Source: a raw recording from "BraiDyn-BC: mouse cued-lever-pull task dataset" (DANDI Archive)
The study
Wide-field calcium imaging of mouse dorsal cortex over 15 training sessions. Water-restricted, head-fixed mice learn to pull a lever with the right forelimb within 1 s of a tone and hold it for a water drop.

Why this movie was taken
One of many recordings linking cortical activity to behaviour; not chosen for its content. Awake female VG1-GC#109 (VGluT1-Cre::Ai162, 131 days old), training day 11. GCaMP6s in excitatory neurons reports population calcium, through intact skull. Olfactory bulbs top, visual cortex bottom, left hemisphere left. Left panel: blue-excited fluorescence, fixed contrast. Right: blue minus violet dF/F (reduces blood-flow signals; some remain on vessels), against each pixel's 25th percentile in this clip, -6.0% (black) to +57.4% (white). Clip 0 to 59.4 s, 199 frames, about 0.3 s each (9 raw frames averaged), so faster events blur. Tones (0.2 s): 3.8 s (successful pull, water 4.0 s) and 51.4 s (missed, no water). Lever also pulled without a tone; longer pulls 4.0-7.7, 9.7-11.7, 13.5-15.0, 18.3-20.1, 20.5-21.8, 35.1-38.1, 54.5-56.0 s. Licks accompany many pulls. Motion-corrected by the authors; no bleaching correction. Spatial scale not recorded.

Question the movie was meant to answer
How does activity across dorsal cortex vary over time and between regions, and does it relate to tones, pulls, licking, water or body movement?

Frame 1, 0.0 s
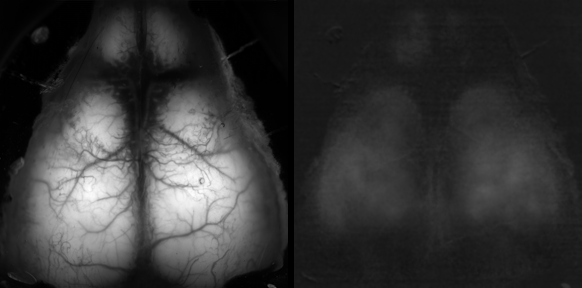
The dorsal cortex of an awake mouse lies here beneath intact skull, with the olfactory bulbs in front, then frontal and motor areas, somatosensory cortex behind and lateral to them, and visual and retrosplenial cortex at the back. Excitatory neurons carry GCaMP6s: spiking opens voltage-gated calcium channels, calcium binds the sensor, and fluorescence rises within a fraction of a second but decays more slowly. Each pixel therefore pools many cells, their dendrites and axons, so local and incoming activity cannot be separated. Blood absorbs light, which is why pial vessels and the midline sinus stand out dark against the resting fluorescence.

The task asks the mouse to turn a tone into a right forelimb pull, which known anatomy assigns mainly to left motor cortex, and then to lick for water. The recording can test whether activity stays in that circuit or spreads.

Before the first tone, the cortex is mildly active rather than silent. GCaMP6s signal is modestly above baseline, by very roughly a tenth, across frontal and central-lateral cortex of both hemispheres, probably motor and somatosensory areas, slightly more on the right. Posterior, presumably visual, cortex stays near baseline, and the left bulb is faintly raised. The mouse is already touching the lick sensor (0.0–0.3 s) and about to pull the lever briefly (0.2–0.4 s), without a tone, so this bilateral pattern probably accompanies self-initiated licking and limb movement, with arousal possibly adding to it.

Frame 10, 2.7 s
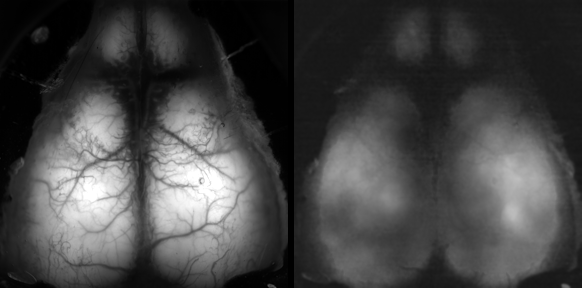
Well before the tone, excitatory populations across both hemispheres become strongly active, and the most active territory moves within about two seconds. GCaMP6s signal first rises in central, more medial cortex on both sides, probably limb and trunk somatosensory areas, while a posterolateral patch that may be barrel cortex lags. By 1.8 s activity has shifted forward and laterally, toward likely forelimb and face areas, and the medial zone has faded. Signal then spreads back over posterior cortex, and a compact focus appears in right posterolateral cortex, perhaps the edge of barrel cortex, reaching roughly 35-40% dF/F with a much weaker counterpart on the left.

The rise follows a brief uncued pull and licking that end by 0.4 s, yet it keeps growing for over two seconds, while the load sensor reads 1.3–1.5 times its session average. Continuing body, limb or whisker movement plus arousal therefore probably supplies the shared drive behind the near-mirror pattern, with callosal links helping to coordinate the sides; the right focus could reflect left-sided sensory input. Both olfactory bulbs also rise, possibly with sniffing. With no tone yet, this activity is not task-cued.

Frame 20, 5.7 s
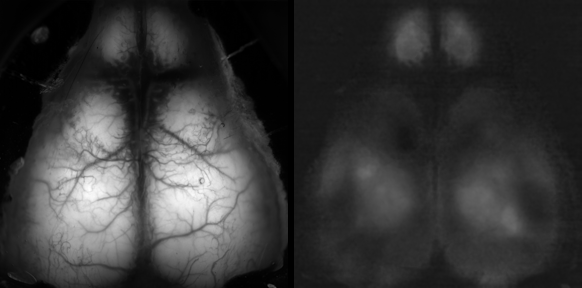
The cortex moves from broad activation to a narrower pattern as the mouse licks, hears the tone, pulls and gets water. Licking begins at 3.4 s, before the 3.8 s tone, and lateral cortex, stronger on the right, is still highly active then although already past its peak. By 4.2 s that activity has dropped, and paired central-medial zones, probably limb and trunk somatosensory cortex, stand out on both sides while body load climbs to about twice its session average. Frontal and posterior cortex then fade, and a posterolateral area, perhaps barrel cortex, is relatively quiet by 5.7 s.

A small focus persists at the anterolateral edge of the left zone with no equally distinct right partner. It may be forelimb somatosensory cortex receiving touch and position signals from the right paw during the sustained pull. The right posterolateral focus outlasts its lateral neighbours, suggesting a separate area rather than simply part of a barrel response.

The bulbs dip near 4.8 s, then brighten above their earlier level while cortex declines, perhaps through sniffing, while licking continues. No discrete tone response is separable from the licking, the pull and the fading earlier activity.

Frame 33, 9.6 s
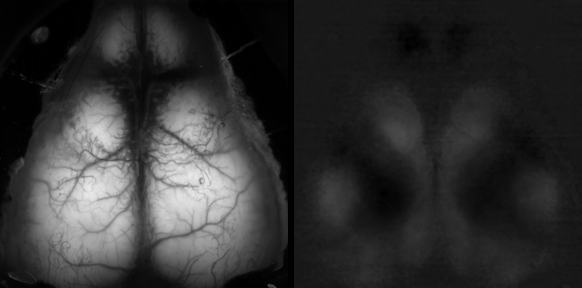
The cortex winds down during the held pull, then reorganizes into a nearly complementary pattern before the next long pull at 9.7 s. The paired central zones, probably limb and trunk somatosensory cortex, fade together from 5.7 to 7.8 s. The lever stays held and body load remains about 1.5 times average over 6–8 s, so stillness does not explain the fade; adaptation of somatosensory input to a steady posture, or the easing of licking, which ends at 7.1 s, could. Around lever release a left posterolateral streak appears, so activity there is not confined to the right.

By 8.4 s most cortex is at or below baseline, apart from that left patch and a faint left medial frontal focus. Since baseline is each area's 25th percentile, this marks its quietest moments rather than proven inhibition, and body load also falls, to 0.2. Frontal zones rise on both sides from 9.0 s, when the lever is briefly touched again (9.1 s), with midline (probably retrosplenial) and lateral, perhaps barrel, cortex following; the left side is stronger and reaches roughly 10% dF/F by 9.6 s. The left bias could reflect preparation of the coming right-forelimb pull, but the brief pull at 9.1 s or a spontaneous network shift could also produce it.

Central zones end below baseline, and so do the bulbs, which had stayed raised until about 8.4 s, after cortex had declined.

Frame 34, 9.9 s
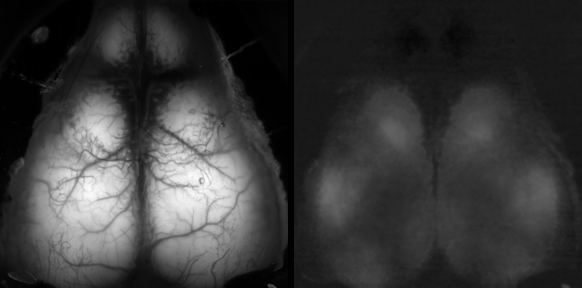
As the uncued pull begins at 9.7 s and licking follows at 9.8 s, excitatory populations across both hemispheres become more active within about one frame. GCaMP6s signal climbs most clearly in the frontal zones, probably motor cortex, and in lateral, perhaps barrel, cortex, reaching very roughly 15% dF/F. Posterior cortex brightens more weakly. The central, probably limb and trunk, zones rise from below baseline to slightly above it but remain the least active part of the central cortex.

Right frontal cortex nearly catches up with the left, so the earlier left bias shrinks just as the right forelimb moves. A one-sided motor command alone would not predict this. More likely, shared drive from licking, other movement and arousal recruits both sides, with callosal connections helping to match them. Since no tone sounded, this is not an auditory response. The bulbs stay below baseline, so the increase is not uniform across the brain surface. The frontal and lateral areas had begun to rise in the preceding frame and the central zones had not, so the former lead, although their own order is hidden by frame averaging.

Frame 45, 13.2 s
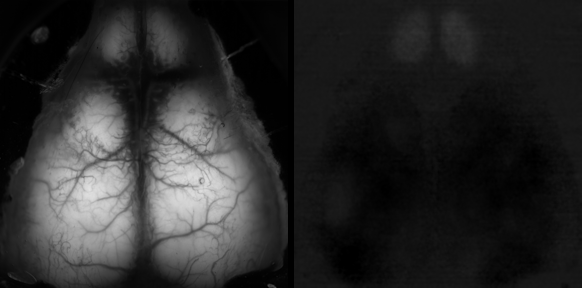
The uncued pull carries the cortex through a sequence like that of the rewarded pull, then into quiet. By 10.5 s the frontal activity has faded and the paired central zones, probably limb and trunk somatosensory cortex, have taken over. This fits movement-related drive giving way to touch and position feedback, although the bilateral pattern, and the licking recorded until 11.1 s, imply more than right-forelimb input. Because neither tone nor water accompanies this pull, the central response does not depend on them.

Around release at 11.7 s, an anterolateral band, perhaps forelimb to face cortex, and the right posterolateral focus stay active while the probable barrel area between them falls, supporting their being separate areas. By 12.6 s the frontal and lateral areas are below baseline, and by 13.2 s most of cortex is, as the body quietens (load 0.4 over 12–14 s). Faint left lateral and frontal patches are spared, resembling 8.4 s, before the previous pull.

The bulbs rise from 10.5 s, about 0.6 to 0.9 s after cortex, stay high through 12.0 s and fade last, so they follow cortex with a delay, possibly with sniffing.

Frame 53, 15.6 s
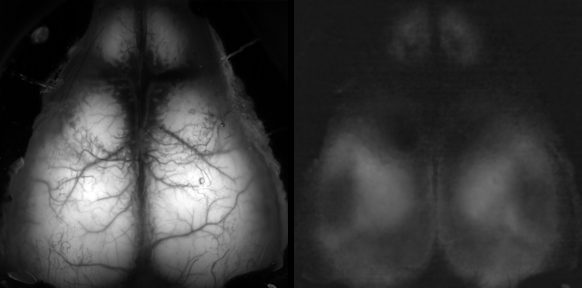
The third long pull, again without a tone or water but with licking from its start, recruits the same central zones, so their activation now recurs across three pulls. As the pull starts at 13.5 s, most cortex rises from below baseline to near or slightly above it, with faint midline, left medial frontal and left posterolateral signal. By 14.1 s the probable limb and trunk zones lead, and a small focus reappears at the left zone's anterolateral edge with a slightly weaker right partner. Its recurrence supports right-paw sensory input, though motor activity could contribute.

Medial frontal cortex then falls to baseline or below. Around release at 15.0 s the central zones strengthen to very roughly 15–20% dF/F and extend toward likely forelimb and face cortex, while the probable barrel area stays relatively quiet. The mouse soon pulls again (from 15.4 s) and resumes licking at 15.6 s, and body load is well above average over 14–16 s, so continuing movement probably drives this. Release alone is insufficient: these zones had faded at the first release. The bulbs dip as cortex rises, then recover by 15.6 s, trailing it again.

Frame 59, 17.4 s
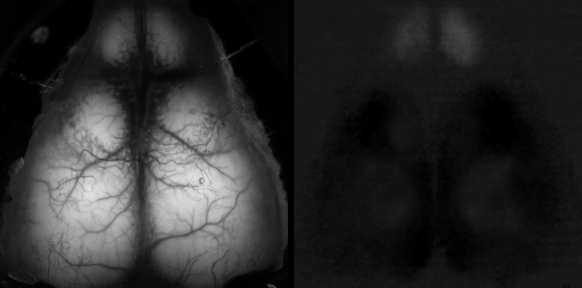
Somatosensory populations stay active as the mouse pulls a second time (15.4–16.3 s), then shut down together across both hemispheres just after it lets go. From 15.6 to 16.5 s the central zones hold their GCaMP6s signal, while an anterolateral band, probably forelimb to face cortex, separates from them and posterolateral streaks persist on both sides. The probable barrel area stays quieter inside this surround. The second pull and brief licking at 15.6–15.9 s supply a likely source of limb and face input, which explains why activity outlasts the first release.

Most of the loss comes between 16.5 and 17.1 s, fast for a slowly decaying sensor, suggesting that firing falls abruptly. By 17.4 s lateral frontal cortex is lowest, at about -6%, through reduced excitation, inhibition or residual blood signal; the central zones stay near baseline. Left medial frontal cortex is also relatively spared, as at 8.4 and 13.2 s.

The bulbs brighten until about 16.8 s as cortex falls, then fade, the right more slowly, again following cortex late.

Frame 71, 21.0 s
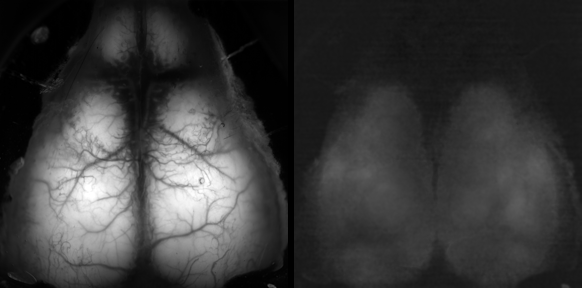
The fourth long pull (18.3–20.1 s) barely engages somatosensory cortex, breaking the pattern of the previous three. It is also the only one of the four without a recorded lick, and body load is low (0.3 over 18–20 s). Around its start, midline retrosplenial (roughly 10%), medial frontal and lateral, probably barrel, populations rise slightly, the frontal signal strongest on the left. By 19.2 s most cortex is back below baseline, and the probable limb and trunk zones stay low through the hold. Holding the lever is therefore not enough to drive them; the earlier responses probably reflected accompanying body, face or licking movements.

Left medial frontal activity faintly precedes the pull again, but it persists during the hold and becomes bilateral, so it is not purely preparatory. By 20.4 s it joins a midline band reaching posterior cortex while lateral somatosensory cortex sits near its quietest, perhaps a quiet-state association network.

The next uncued pull starts at 20.5 s and licking at 20.7 s. By 21.0 s nearly all dorsal cortex is active, roughly 10–15% dF/F, strongest laterally and posterolaterally. This switch, within 0.6 s, suggests widespread movement or arousal drive. The left bulb, below baseline since 18.3 s, and the right, hovering near it, only reach baseline by then.

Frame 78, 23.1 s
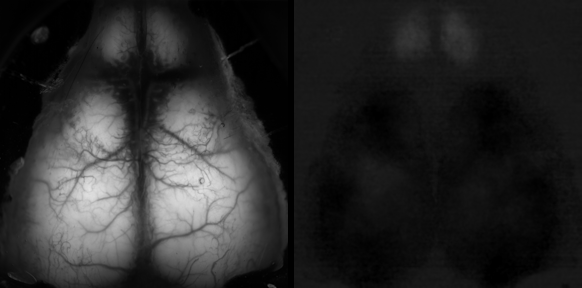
The fifth pull, with licking at 20.7–21.5 s, restores the sequence that the lick-free fourth lacked: broad activation, then somatosensory activity, then widespread quiet. Medial frontal populations fade first: they peak at 20.7 s, are already falling when the rest of cortex peaks at 21.0 s, and reach baseline by 21.6 s. The paired central zones, probably limb and trunk cortex, stand out on both sides before release at 21.8 s. By 22.2 s they reach very roughly 15–20% dF/F and join an anterolateral band, probably forelimb to face cortex. The probable barrel area, active at 21.0 s, has already dropped out. This order fits a movement bout passing from general drive to body and face feedback, although sensory and motor contributions cannot be separated.

Most of the remaining signal disappears between 22.2 and 22.8 s, again suggesting an abrupt drop in firing. Lateral and frontal cortex end lowest, with residual blood signal possibly contributing. The bulbs rise from about 21.6 s, roughly a second behind cortex, peak near 22.2 s with the right slightly stronger, and outlast it.

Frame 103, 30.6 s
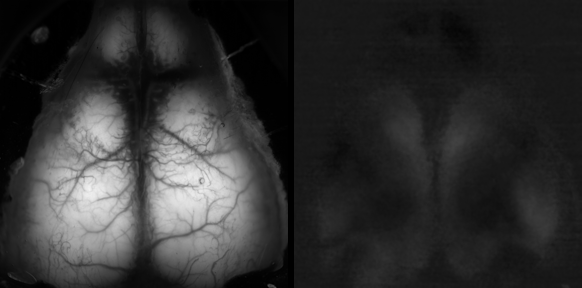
Excitatory populations run through one abortive and two fuller activations, the fuller ones each with a brief uncued pull and licking, so the sequence needs no tone, water or long hold. First, with no recorded pull or lick, medial frontal and lateral, probably barrel, patches brighten on both sides at 23.7 s, spread to roughly 10% across frontal and lateral cortex at 24.0 s, and are gone by 24.6 s without engaging the central zones much. This front-and-side state can therefore occur without leading to a pull.

The mouse then pulls and licks (25.0–25.8 s). Nearly all dorsal cortex is active by 25.2 s, and the central zones lead by 25.5 s with compact anterolateral foci of roughly 20% dF/F on both sides. This symmetry weakens the earlier right-paw reading, since the lever is worked with the right forelimb. By 27.0 s only faint central signal remains, stronger on the right. A second wave at 28.2 s, during a pull of 27.9–28.6 s with licking, favours frontal and lateral cortex, with some residual blood signal along vessels, then gives way to widespread quiet at 29.4 s. Activity returns as paired medial frontal bands continuing toward retrosplenial cortex, plus a right-biased lateral patch, perhaps barrel cortex. This resembles 20.4 s and may be a spontaneous network state or preparation.

The bulbs peak at 26.4–26.7 s and again, weakly, near 29.1 s, 0.6 to 0.9 s after each cortical wave, so their darkness during the waves reflects delay more than opposition.

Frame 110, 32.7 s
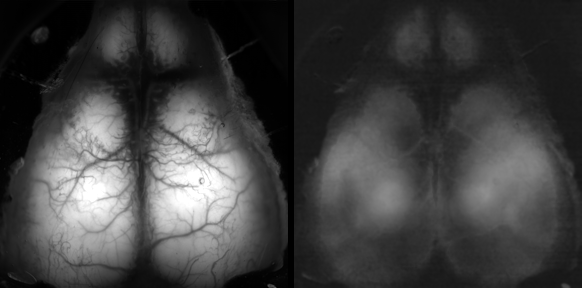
Excitatory populations move from the medial frontal and lateral pattern into a strong somatosensory state around another uncued pull (31.2–32.2 s) with licking (31.3–31.8 s). Until 31.2 s the frontal and probable barrel areas are active while the central zones stay low, so here the medial frontal state leads the pull by under a second. The lateral bias flips from right to left at 30.9 s before both sides become similar, so it is not a fixed asymmetry.

Between 31.2 and 31.8 s the medial frontal and retrosplenial signal fades as the paired limb and trunk zones and anterolateral forelimb-to-face cortex emerge. These zones climb to very roughly 25% dF/F by 32.7 s, with raw fluorescence also brightening, while activity spreads through much of lateral cortex and the probable barrel areas stay weaker. The climb continues after the lever is released and licking stops, with body load well above average from 32 s, so continuing body or face movement probably sustains firing, although vessel-shaped signal shows some residual blood contribution.

The bulbs are darkest around 30.9–31.5 s but brighten by 32.4 s, about a second behind cortex, so they again look delayed rather than opposed; a shared arousal or sniffing bout could engage both.

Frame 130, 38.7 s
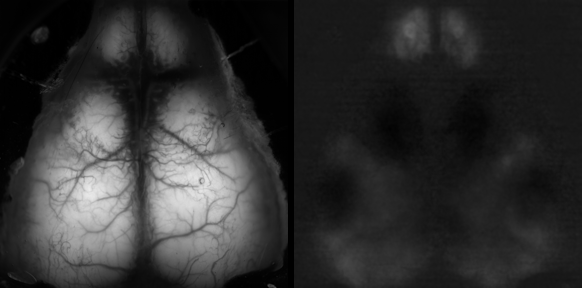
Excitatory populations reach one of the strongest states of the clip before the uncued pull, then pass to body and face cortex during the hold. Lateral cortex on both sides, probably barrel and face areas, climbs from 33.0 s to peak above 50% dF/F at 33.9–34.2 s, with frontal cortex also raised, and is still high but falling at 34.8 s. No tone, pull or lick is recorded until licking resumes at 34.9 s and the pull starts at 35.1 s, yet body load is about 1.7 times average, so a bout of whisking or other face and body movement with arousal is the likelier drive. The bright streaks hugging the sinus may include residual blood signal.

By 35.7 s lateral activity has fallen and the central limb and trunk zones join the anterolateral band. By 36.6 s the probable barrel area, recently among the most active, is a quiet pocket inside an active surround, perhaps through reduced whisker input or inhibition. The central zones persist at roughly 20% through 37.8 s, with body load still high, so they need not fade during a hold, as they did in the first pull.

After release at 38.1 s, cortex falls sharply, with frontal and barrel areas lowest, while the bulbs remain active.

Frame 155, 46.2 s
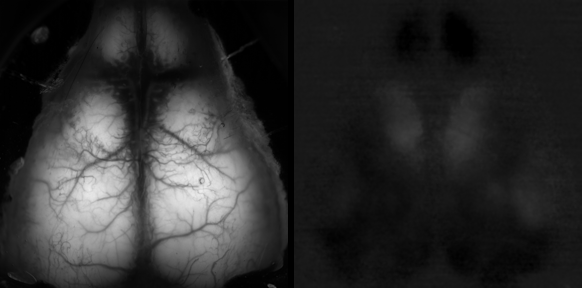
Excitatory populations complete another full cycle with a brief uncued pull (41.7–42.7 s) and licking, passing from quiet through broad activation and a somatosensory state to a medial frontal state. After the 38.7 s fall, the somatosensory surround briefly rebounds at 39.0–39.6 s, as the mouse licks (38.9–39.1 s). Weak medial frontal bands appear from 40.8 s, when the body is almost still, about 0.9 s before the pull. By 42.0 s nearly all dorsal cortex is active, with lateral cortex and the paired central zones strongest by 42.6 s. By 43.8 s the central zones and their surround remain while the probable barrel area drops into a quieter pocket and frontal cortex falls below baseline. The movement bout that includes the pull, licks and another brief pull at 43.4 s is the likely drive.

By 45.0 s lateral cortex is near its quietest and an anterior frontal arc is active on both sides, perhaps the anterolateral motor area, whose neurons fire around licking and forelimb pulls in other work (PMC10255067), though neither is recorded here. By 46.2 s activity has shifted to paired medial frontal bands, with a right posterolateral patch and low visual cortex.

The bulbs peak near 43.8 s, as cortex narrows, and are below baseline at 46.2 s, especially on the right. Low bulbs also accompanied the medial frontal states at 20.4 and 30.6 s, so this may be a recurring low-sniffing, quiet state.

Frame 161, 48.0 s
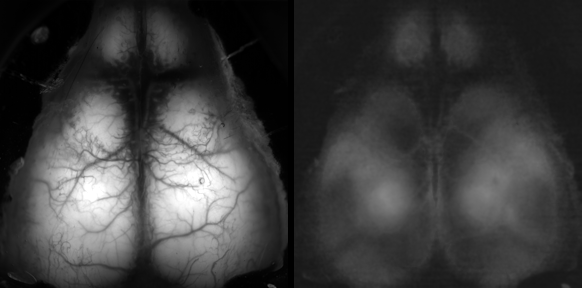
Excitatory populations run quickly from the medial frontal state into a full body-somatosensory state around another uncued pull (46.5–47.6 s) with licking (46.5–47.3 s). At 46.5 s, as the pull begins, the medial frontal bands strengthen and lateral patches, perhaps barrel cortex, appear on both sides; by 46.8 s nearly all dorsal cortex is active. Medial frontal signal then fades while the paired limb and trunk zones keep rising, to very roughly 25% dF/F by 48.0 s, joined by anterolateral forelimb-to-face cortex. The probable barrel area becomes a quieter pocket. This order resembles 20.4–22.2 s and 30.6–32.7 s, where medial frontal bands also came just before a pull, so the state may often precede a movement bout, through preparation or rising arousal. In other lever-pull work, motor and limb cortex signals change seconds before self-initiated pulls (PMC9671502). The central zones keep rising after the lever is released, so other body movement probably helps drive them.

The bulbs stay dark through 46.8 s and exceed baseline only around 47.4 s, lagging cortex by about a second, perhaps as sniffing begins. Vessel-shaped signal along the midline grows by 48.0 s, probably a blood or tissue-movement effect that the correction does not fully remove.

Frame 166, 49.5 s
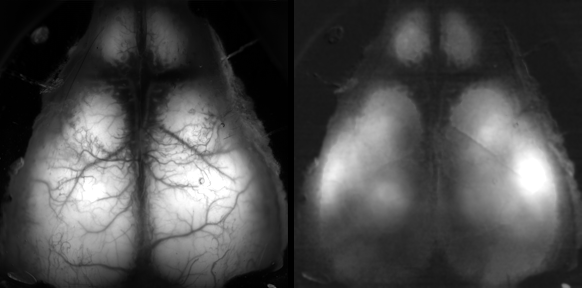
Excitatory populations hand over from body to face-related cortex and build one of the strongest responses of the clip, still before the second tone and with no lever pull or lick recorded. From 48.3 s the anterolateral cortex, probably face and perhaps forelimb territory, climbs on both sides. The right grows faster and exceeds about 57% dF/F by 49.2 s, with its active core widening by 49.5 s. A smaller right frontal focus rises with it, perhaps motor cortex linked to this sensory area. The left limb and trunk zone persists but no longer leads, and posterior cortex stays low.

The steady build-up over about 1.2 s suggests continuing firing, perhaps during whisking, grooming or other face movement, since licking is not detected and body load is only slightly above average (1.2 over 48–50 s). The right bias would fit stronger input from the left face or paw.

The bulbs also brighten, the left more strongly, possibly with sniffing. The midline vessel signal peaks at 48.3 s and largely disappears by 48.9 s, fast for slow vessel dilation; a brief change in sinus blood or tissue movement could produce it.

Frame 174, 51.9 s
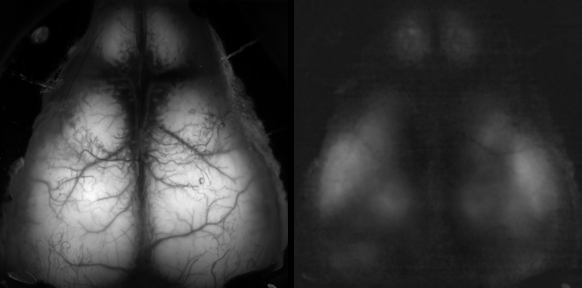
The strong face-related response winds down through the second tone, which the mouse misses. Right anterolateral cortex, probably face and perhaps forelimb territory, stays at its peak through 49.8 s, then drops by 50.4 s. Both sides hold a strong plateau to about 51.3 s, longer than sensor decay alone would easily explain, so firing probably continues. The left declines less and matches the right by then, so the bias was a transient burst on top of shared bilateral drive.

Activity keeps falling across the 51.4 s tone, and faster afterward, with no distinct added response, although auditory cortex may lie at or beyond the lateral edge. By 51.9 s medial frontal cortex is near baseline, while lateral cortex and faint paired limb and trunk zones persist. Neither lever nor lick sensor is touched and body load is low (0.4 over 50–52 s), so a competing body movement does not explain the miss; face movement or lapsed attention might. The rewarded tone also met fading activity, so this state alone does not predict failure, though then the mouse was already licking.

The bulbs fade from 49.8 s to about baseline at 51.0 s, well ahead of lateral cortex, then recover after the tone, possibly with sniffing.

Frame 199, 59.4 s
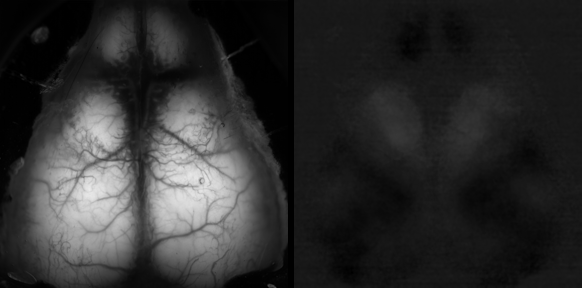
Excitatory populations fall quiet after the missed tone, then run one more full cycle around an unrewarded pull, 3 s too late to count. At 53.1 s most of cortex is at or below baseline, lateral frontal areas lowest. Medial frontal cortex rises from 54.0 s, and by 54.3 s, as licking (54.4–55.5 s) and the pull (54.5 s) begin, it and a left lateral, perhaps barrel, patch join a broad rise. During the hold this gives way to the paired limb and trunk zones and the forelimb-to-face band, roughly 20% dF/F at 55.8 s, around a quiet probable barrel pocket. The zones outlast release at 56.0 s, and lateral cortex brightens again at 56.1–56.4 s, just before a second brief pull at 56.6 s; body load is about 1.5 times average throughout, so movement probably sustains them, and no water is needed.

By 58.2 s cortex and body are quiet again; by 59.4 s paired medial frontal bands return while the central zones stay low. The bulbs peak near 57.0 s, as cortex declines, then go dark, as in earlier medial frontal states. Bright streaks flank both sides of the midline sinus at 54.3–54.6 s, as movement begins. Their symmetry argues against a simple sideways shift; movement can raise intracranial pressure and alter venous outflow (PMC8802326), so a brief change in sinus blood is plausible. The cycle therefore follows movement and internal state more than tone or reward.

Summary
Excitatory neurons across the dorsal cortex turn spiking into calcium entry, which GCaMP6s reports as pooled regional activity. Sensory input, arousal and callosal links probably coordinate the two hemispheres, which were usually near mirror images. The cortex repeatedly cycled through a recognisable, though variable, sequence, mostly around self-initiated pulls with licking. Medial frontal populations were often active first (20.4, 30.6, 46.2 s), then broad activity spread through frontal and lateral cortex (9.9, 21.0, 46.8 s). Central zones, probably limb and trunk somatosensory cortex, and an anterolateral forelimb-to-face band followed (22.2, 32.7, 48.0 s). The probable barrel area often fell quiet inside this active surround. Most of cortex then dropped below baseline (13.2, 23.1 s), sometimes within about 0.6 s; since baseline is each area's 25th percentile, this means its quietest moments, not proven inhibition. The strongest responses, at 33.6–34.8 and 49.2–49.8 s, were in lateral or anterolateral cortex, outside any pull. By 59.4 s the medial frontal state had returned, with somatosensory cortex and the bulbs low.

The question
Largely yes for movement, no for tone and water. Activity varies by region and over seconds: frontal and lateral cortex lead at 9.9 s, most of cortex is quiet at 23.1 s, and medial frontal bands stand out at 46.2 and 59.4 s. Every pull of at least 0.7 s that came with licking engaged the central zones, whether long (9.7, 13.5, 54.5 s) or about 1 s (25.0, 27.9, 31.2, 41.7, 46.5 s). The one long pull without licks and with little body load (18.3 s) did not, so holding the lever is not enough. Central-zone activity ranked closely with body load in 2 s bins (rank correlation about 0.86), as it did in two other recordings of this mouse, one at rest without tones or water (0.84–0.91). Medial frontal activity did not. Neither tone evokes a separable response, and water is not required. Licking, body movement and arousal overlap too much to be separated here, face and whiskers are unrecorded, and one success and one miss cannot explain performance.

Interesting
First, the probable barrel area is active early, then becomes a quiet pocket while neighbouring body areas stay active (22.2, 36.6, 48.0 s). Whisking may stop before limb movement, or inhibition may suppress it. I am confident of the pattern, less of the area's identity; whisker mapping, whisker video and interneuron imaging would test this.

Second, medial frontal bands often appear within about a second before a pull (20.4, 30.6, 46.2 s) while somatosensory cortex is low, but a similar state at 24.0 s faded with no immediate pull, and at 18.3–20.1 s it persisted through a hold. They could reflect preparation or a quiet state with rising arousal. My confidence is moderate for the order and low for the cause; pupil and body tracking across sessions, then brief optogenetic silencing, could separate these.

Third, the olfactory bulbs trail the central zones by about 0.9 s (correlation about 0.8), which explains why they are dark in medial frontal states (46.2, 59.4 s) and bright as cortex falls (23.1 s). Their raw blue-excited signal changes almost as much as the corrected one, so blood flow is unlikely to explain most of it. Bulb excitatory cells responding to sniffing after a movement bout are plausible but unproven; recording respiration, with GCaMP-free control mice, would test this.

